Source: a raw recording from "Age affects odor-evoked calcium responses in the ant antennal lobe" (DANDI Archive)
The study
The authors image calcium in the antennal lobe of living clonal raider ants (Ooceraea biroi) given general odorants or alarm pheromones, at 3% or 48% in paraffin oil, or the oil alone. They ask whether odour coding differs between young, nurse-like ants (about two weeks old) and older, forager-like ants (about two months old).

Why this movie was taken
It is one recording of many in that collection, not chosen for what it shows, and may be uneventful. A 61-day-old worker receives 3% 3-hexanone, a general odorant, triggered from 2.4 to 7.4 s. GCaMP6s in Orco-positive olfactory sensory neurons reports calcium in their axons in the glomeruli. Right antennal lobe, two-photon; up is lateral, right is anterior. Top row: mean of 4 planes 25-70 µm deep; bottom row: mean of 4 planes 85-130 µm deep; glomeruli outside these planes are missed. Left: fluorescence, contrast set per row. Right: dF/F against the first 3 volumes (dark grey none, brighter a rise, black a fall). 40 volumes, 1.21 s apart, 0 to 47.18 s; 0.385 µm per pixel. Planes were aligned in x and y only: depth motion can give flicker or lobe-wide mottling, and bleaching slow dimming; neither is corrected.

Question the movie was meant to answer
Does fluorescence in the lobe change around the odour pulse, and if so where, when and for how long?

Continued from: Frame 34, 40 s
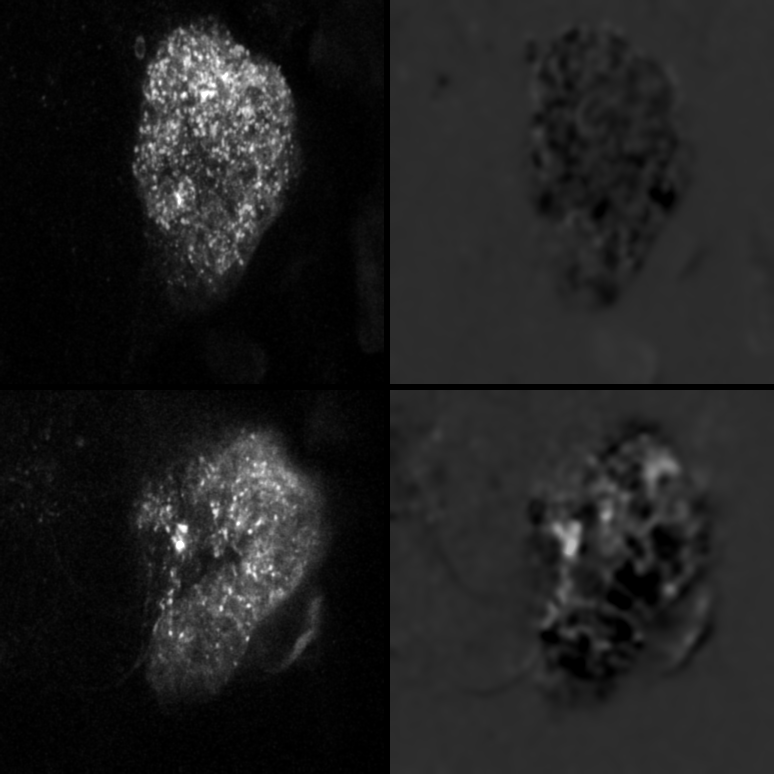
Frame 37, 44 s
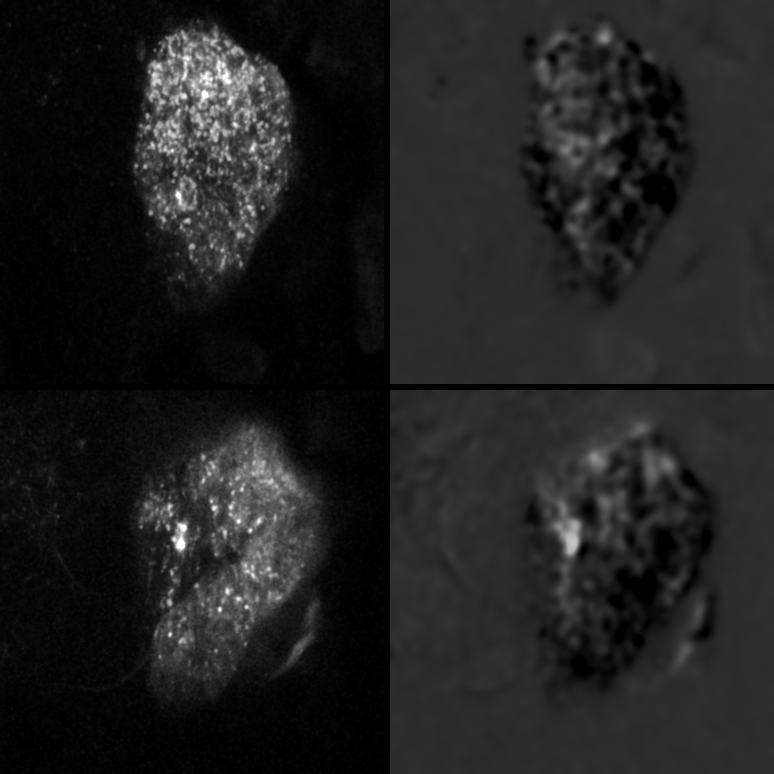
The Orco axons in the lateral, anterior glomerulus now show their weakest GCaMP6s rise since the response began, about 36 s after the pulse. The spot holds at 41 s, softens at 42 s and is a dim, broken patch by 44 s, little brighter than its surroundings. This fits the last part of a slow calcium clearance already long under way, but the brain is probably shifting in depth again. The superficial terminals break into a coarse mosaic with deep anterior falls, as they did at 34 s, when the spot was distorted and later recovered.

The second lateral rise reappears at 42 s, before the mosaic is fully developed, and persists at 44 s. Its return with another shift strengthens displaced terminals as its cause. The posterior cluster lengthens and stays bright in fluorescence and dF/F, while the chain running medially from it strengthens at 42 s, then fades. A sustained calcium rise in the cluster remains possible, with movement reshaping it.

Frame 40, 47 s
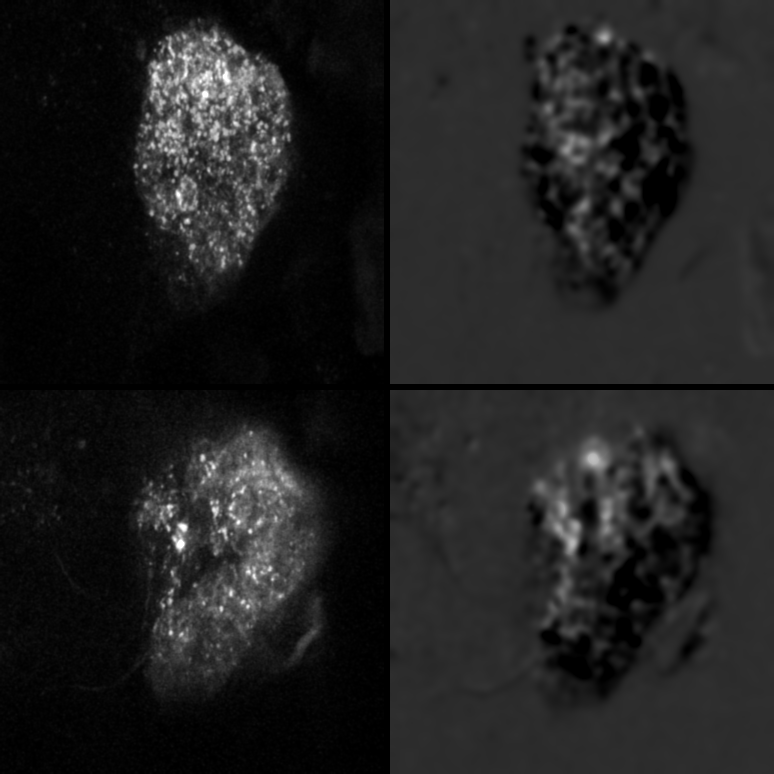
The Orco axons in the lateral, anterior glomerulus do not regain their compact rise, leaving weak streaks 10 to 15% above baseline almost 40 s after the pulse. This suits nearly completed calcium clearance, but the brain has probably settled at another depth: the process beside the anteromedial edge loses its bright flank at 45 s, the medial half of the deep lobe darkens, and the superficial mosaic persists without its medial tissue profile. The response's exact end therefore stays undated.

The second lateral rise sharpens abruptly at 45 s into a round spot and holds to 47 s. Terminals displaced into the dim lobe margin explain this best, though spontaneous calcium is possible. The posterior cluster dims and fragments slightly.

Overall, 3-hexanone probably recruited one glomerulus strongly, or two adjoining ones, within about 2.4 s of the trigger, and weaker axon groups at the centre of the deep lobe and near the medial tip of the superficial lobe. All outlasted the pulse and faded gradually. In a second 3-hexanone recording from this ant the same three places brighten; with 4-methyl-3-heptanol the strong and superficial rises are absent and the central place only drifts. One ant cannot show an effect of age.

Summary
In the ant's antennal lobe, olfactory sensory axons carrying the same receptor generally converge on one glomerulus. An odorant opens Orco-containing channels in the antenna, spikes reach the terminals, and calcium entry there, reported by GCaMP6s, drives transmitter release. The lobe stayed near baseline to 2 s. At 4 s the tissue probably shifted in depth. By 5 s, about 2.4 s after the trigger, axons in one lateral, anterior glomerulus of the deep lobe, or two adjoining ones, filled with calcium. Their signal peaked near 175% above baseline at 7 to 8 s, fell to half by about 22 s and to a quarter or less from 35 s, and was weak streaks by 47 s. Two weaker rises, each about 60 to 75% at most, probably mark further inputs: a small spot and streak near the medial tip of the superficial lobe from 6 s, and a patch at the centre of the deep lobe that was clear by 7 s. Both subsided by about 35 s. A posterior cluster brightened abruptly at 13 s and stayed bright to the end, without clear timing to the odour. Repeated shifts, notably around 34 and 44 s, probably caused most of the mottling and blurred the response's end.

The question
Yes, fluorescence changes around the pulse. The strongest rise, at the lateral, anterior side of the deep lobe, appears by 5 s; its onset, shape and steady position make real sensory input the best explanation. Its decline is gradual, half gone roughly 15 s after odour offset, but its exact end is lost in shifted tissue. The superficial medial and deep central rises are probably weaker responses. A second 3-hexanone recording from this ant shows all three in the same places, while its 4-methyl-3-heptanol recording lacks the strong and superficial rises and shows only slow drift at the centre. That argues against movement or a mere puff of air, though no oil-only trial was compared. A medial deep patch is possible but unproven; the second lateral patch also appears late with the other odour and is probably displaced tissue. One ant cannot show an age effect.

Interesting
1. The responding axons hold raised calcium for tens of seconds after a 5 s pulse. This could mean lingering odour, prolonged firing or slow calcium clearance. Fly sensory axons also show prolonged calcium changes after odour offset (PMC5960692). I am confident it outlasts the pulse, but not why. Measuring odour at the antenna, recording sensory spikes and repeating trials with a calcium-insensitive label would separate these.

2. The posterior cluster brightens by more than half within one volume at 13 s, while the tissue around it barely changes. It could be spontaneous sensory activity, known from pupae of this species (PMC13733831), or displaced bright terminals. In this ant's other two recordings it does not repeat with 3-hexanone, but jumps at about 25 s with the other odour. My confidence in real calcium is moderate. Odour-free recordings with a structural label would test it.

3. At 47 s, bright puncta in the deep lobe form a ring around a dimmer centre. Sensory terminals may line a glomerulus's outer layer, as in honeybees (PMC4148592). Confidence is low, because this is one ring in averaged planes. High-resolution stacks with synaptic staining could show whether terminals avoid the core.

